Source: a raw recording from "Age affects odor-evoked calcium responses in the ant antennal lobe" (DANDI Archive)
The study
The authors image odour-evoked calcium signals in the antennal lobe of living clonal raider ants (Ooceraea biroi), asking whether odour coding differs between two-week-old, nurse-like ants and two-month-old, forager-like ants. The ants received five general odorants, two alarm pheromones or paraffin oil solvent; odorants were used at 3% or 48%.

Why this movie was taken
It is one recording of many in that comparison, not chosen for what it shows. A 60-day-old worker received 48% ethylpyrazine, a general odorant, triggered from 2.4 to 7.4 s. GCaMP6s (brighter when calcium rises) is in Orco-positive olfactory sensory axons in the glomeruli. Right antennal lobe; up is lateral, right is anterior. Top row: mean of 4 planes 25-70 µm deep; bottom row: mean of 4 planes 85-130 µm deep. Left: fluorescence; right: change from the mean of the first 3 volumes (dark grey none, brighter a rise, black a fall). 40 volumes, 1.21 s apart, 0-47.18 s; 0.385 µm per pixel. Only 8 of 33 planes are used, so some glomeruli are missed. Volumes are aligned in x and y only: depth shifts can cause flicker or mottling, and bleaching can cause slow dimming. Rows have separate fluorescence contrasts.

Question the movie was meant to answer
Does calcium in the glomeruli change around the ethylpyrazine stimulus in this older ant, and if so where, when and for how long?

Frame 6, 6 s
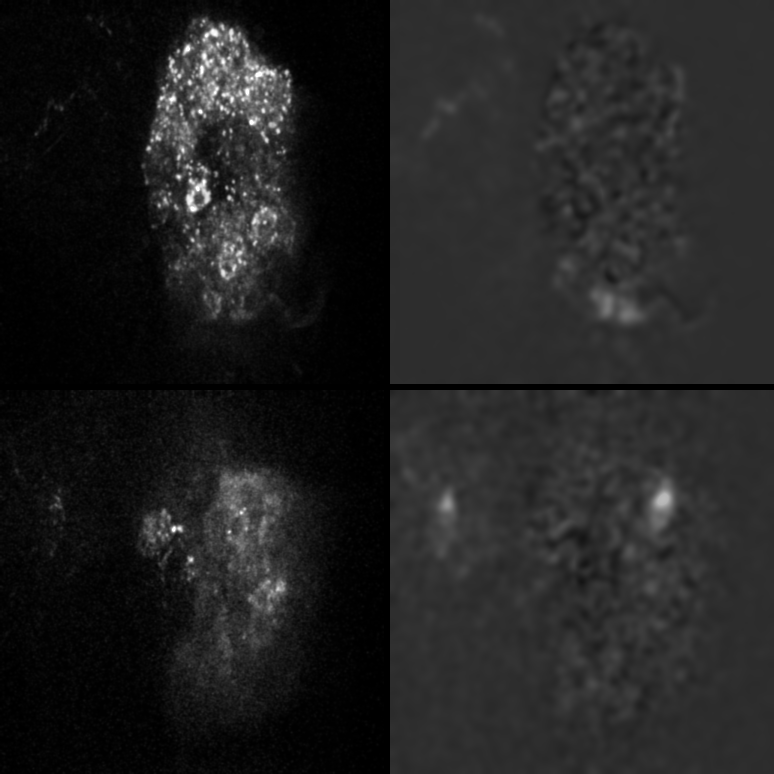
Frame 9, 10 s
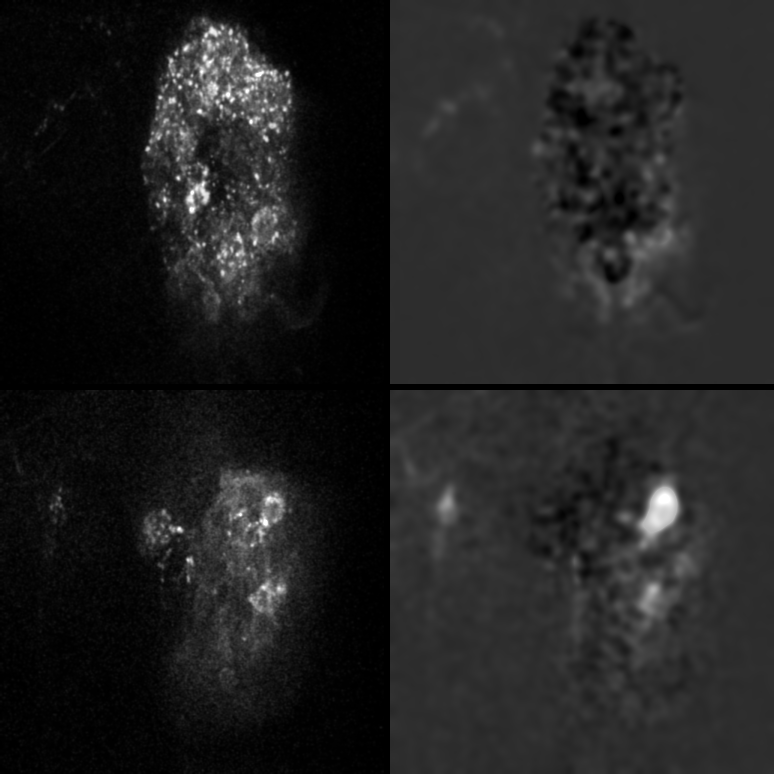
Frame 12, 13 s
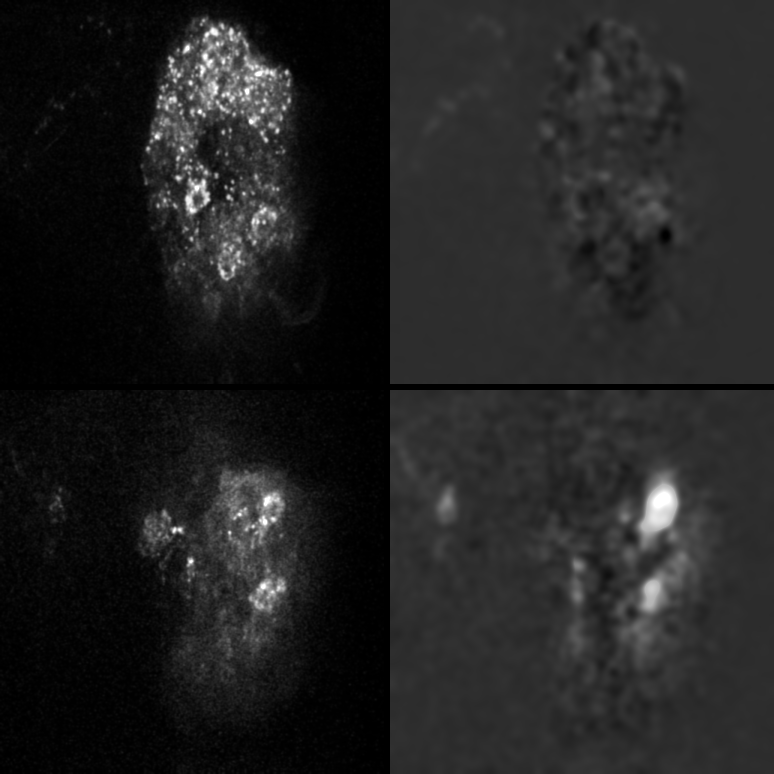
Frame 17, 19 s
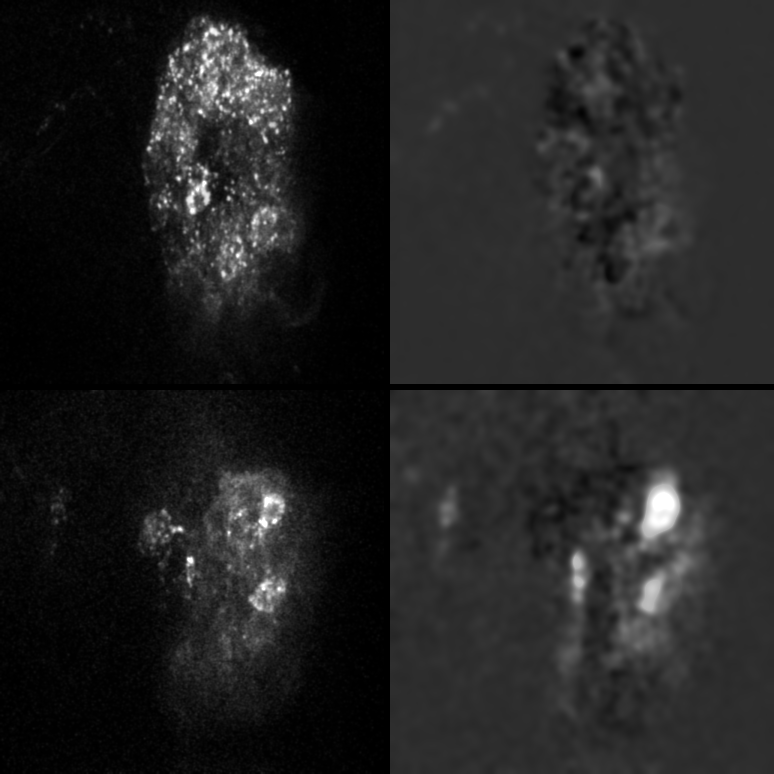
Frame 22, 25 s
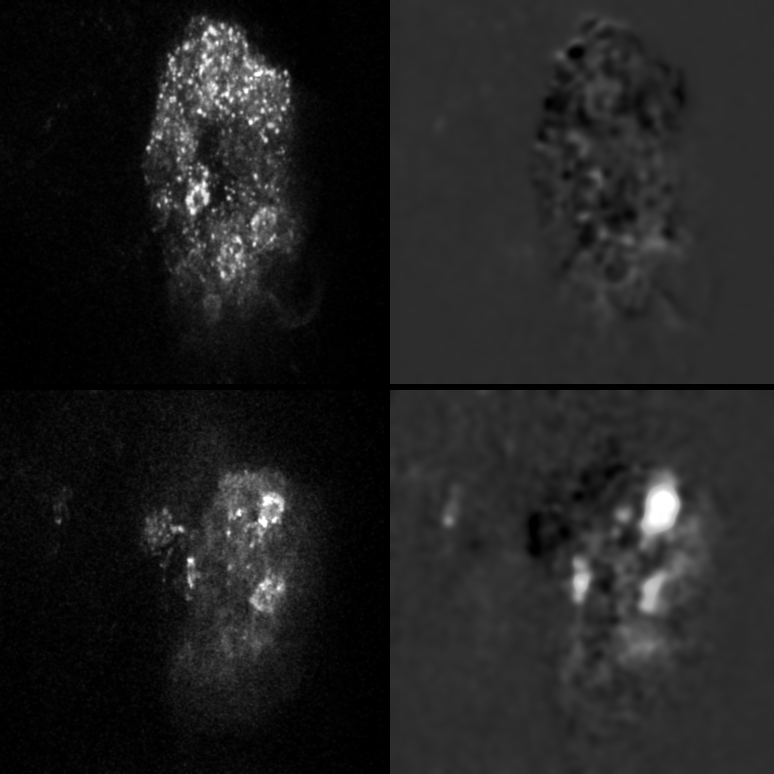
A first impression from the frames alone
Labelled fibres outside the lobe respond before any glomerulus and recover on their own time course. Seen: the processes and spot brighten at 5 s, one volume before the anterolateral glomerulus, peak near 7 s and fade over the following tens of seconds while the glomeruli stay loaded. The background places the indicator in sensory axons in glomeruli and does not explain beaded fibres behind the lobe. The same structures brightened with isopropanol in this ant. Inference: they could be Orco-positive axons that bypass the lobe, off-target neurons such as modulatory or mechanosensory cells that report air flow or arousal, or non-neural labelled tissue. If neural, they form a fast, odour-general channel that nobody intended to record. With 1.21 s volumes and planes scanned in sequence, the one-volume lead is modest evidence.

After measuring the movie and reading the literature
Labelled tissue behind smell centre responds first
In 5 of 6 recordings (3 of 4 ants), tissue behind the ant's smell centre, where the calcium sensor was not expected, brightened about 1-4 seconds after the stimulus was triggered and then faded; in the 4 recordings where both could be timed it rose 1-2 volumes before the main responding glomerulus, but whether odour, moving air or arousal caused it is untested.

The decisive control could not be run: no paraffin-oil, clean-air or unstimulated recording was offered. What follows establishes a stimulus-locked response, not an odour response.

This line is described as expressing GCaMP6s specifically in olfactory sensory neurons, so signal should lie in antennal-lobe glomeruli. Yet beaded fibres and a compact spot behind the lobe brighten after the 2.4 s trigger. Fibres rise 243% and the spot 115%. All five beads measured jump between frames 4 and 5, while a filament beside them barely changes. Diffuse posterior tissue also rises, by 64%, while the shallow lobe stays flat and tissue-free strips show no step.

The posterior rise occurs in 5 of 6 recordings, from 3 of 4 ants, and in those exceeds every one of 27 later windows in both rows. It fails in rec_16048387, although that ant's glomerulus responds. Resolved fibres respond in 4 of 6 recordings, two ants. Where both can be timed, the posterior tissue precedes the main responding glomerulus in 4 of 4 recordings (two ants) by one to two volumes. In the main movie no visible lobe patch rises at frame 5, but 25 of 33 planes are absent, and with isopropanol a second glomerular spot starts in the same frame. 'Before any glomerulus' is therefore not established.

Could processing create it? Averaging four planes dilutes small signals and blurs depth but cannot add a rise; it could hide an early glomerulus, and x-y-only alignment leaves depth shifts. In the main movie lobe similarity barely changes at onset. In the two repeats from this ant it drops at the same frame, and in two other ants posterior signal follows similarity (r up to 0.90), so motion weakens the replication. The fade is also impure: posterior signal ends below baseline in all six recordings.

The preferred inference, about 60%, is off-target or leaky labelling of central neurons signalling stimulus onset or arousal. The nearest paper opened, PMC13692247, finds off-target or leaky GCaMP in larvae of this line, but also real Orco mouthpart axons entering the brain, the main rival. Neither identity nor cause was tested.

The source paper analyses only the lobe in the text I read. The paper founding the adult line could not be opened, so the labelling may already be described. What remains new is the adult stimulus-locked response and its lead. Deciding tests: solvent and airflow-only trials, all 33 planes, faster imaging, and co-staining for Orco.

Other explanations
1. Genuine Orco-positive sensory axons outside the lobe, e.g. from mouthparts (about 22%). For: larval mouthpart axons in this line reach the deutocerebrum. Against: broad diffuse posterior rise. Not traceable in 8 planes.

2. Depth shift or brain movement (about 6% in main; higher in the repeats). For: lobe similarity drops at onset in rec_16043338 and rec_16043239, and posterior signal follows similarity in rec_16046143 and rec_16048387. Against in main: shallow similarity unchanged, static filament, r only 0.28-0.34. The ant may also move because it is aroused, so movement and neural response can coexist.

3. Scattered or stray light, autofluorescence (about 3%). Against: posterior rise precedes the glomerulus; tissue-free strips show no step.

4. Glia or other non-neural labelled tissue (about 7%). Against: beads along thin lines; not excluded.

5. For the lead: plane order in a volume explains less than one volume. Threshold leads are 1-2 volumes, so the one-volume lead in the isopropanol trial is weak. Slow glomerular build-up inflates half-maximum lags.

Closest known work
Nearest opened: PMC13692247, same Orco-GCaMP6s line in larvae: off-target or leaky GCaMP in labral and maxillary cells, and Orco mouthpart axons into the brain. Left as new: adult, extra-lobe, stimulus-locked responses and their lead over the main glomerulus.
PMC11265976 (opened): same dataset, lobe only.
PMC13733831 (opened, about 2,000 characters only): no match.
PMC5063964 (abstract only): mosquito Orco driver labels labellar axons in the subesophageal zone.
PMC13026588 (abstract only): aphid antennal afferents also reach mechanosensory centre and ventral cord.
The 2023 Cell paper on the adult line could not be opened and may describe this labelling.

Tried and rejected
- Anatomical masks from late frames: contaminated by drift or later brightening of other fibres; replaced by fixed boxes and a sliding-window null.
- Early-window pixel masks: partly circular; main 1,336 px up, 85 down, null 38-130; in ethanol 652 px against nulls up to 468, so weak there.
- 'Before any glomerulus': not shown; narrowed to the main responding glomerulus.
- 'Recovers on its own time course': different from the glomerulus, but the rate is confounded by bleaching or drift.
- Searches on antennal tracts, modulatory neurons and driver leak gave no matching report.

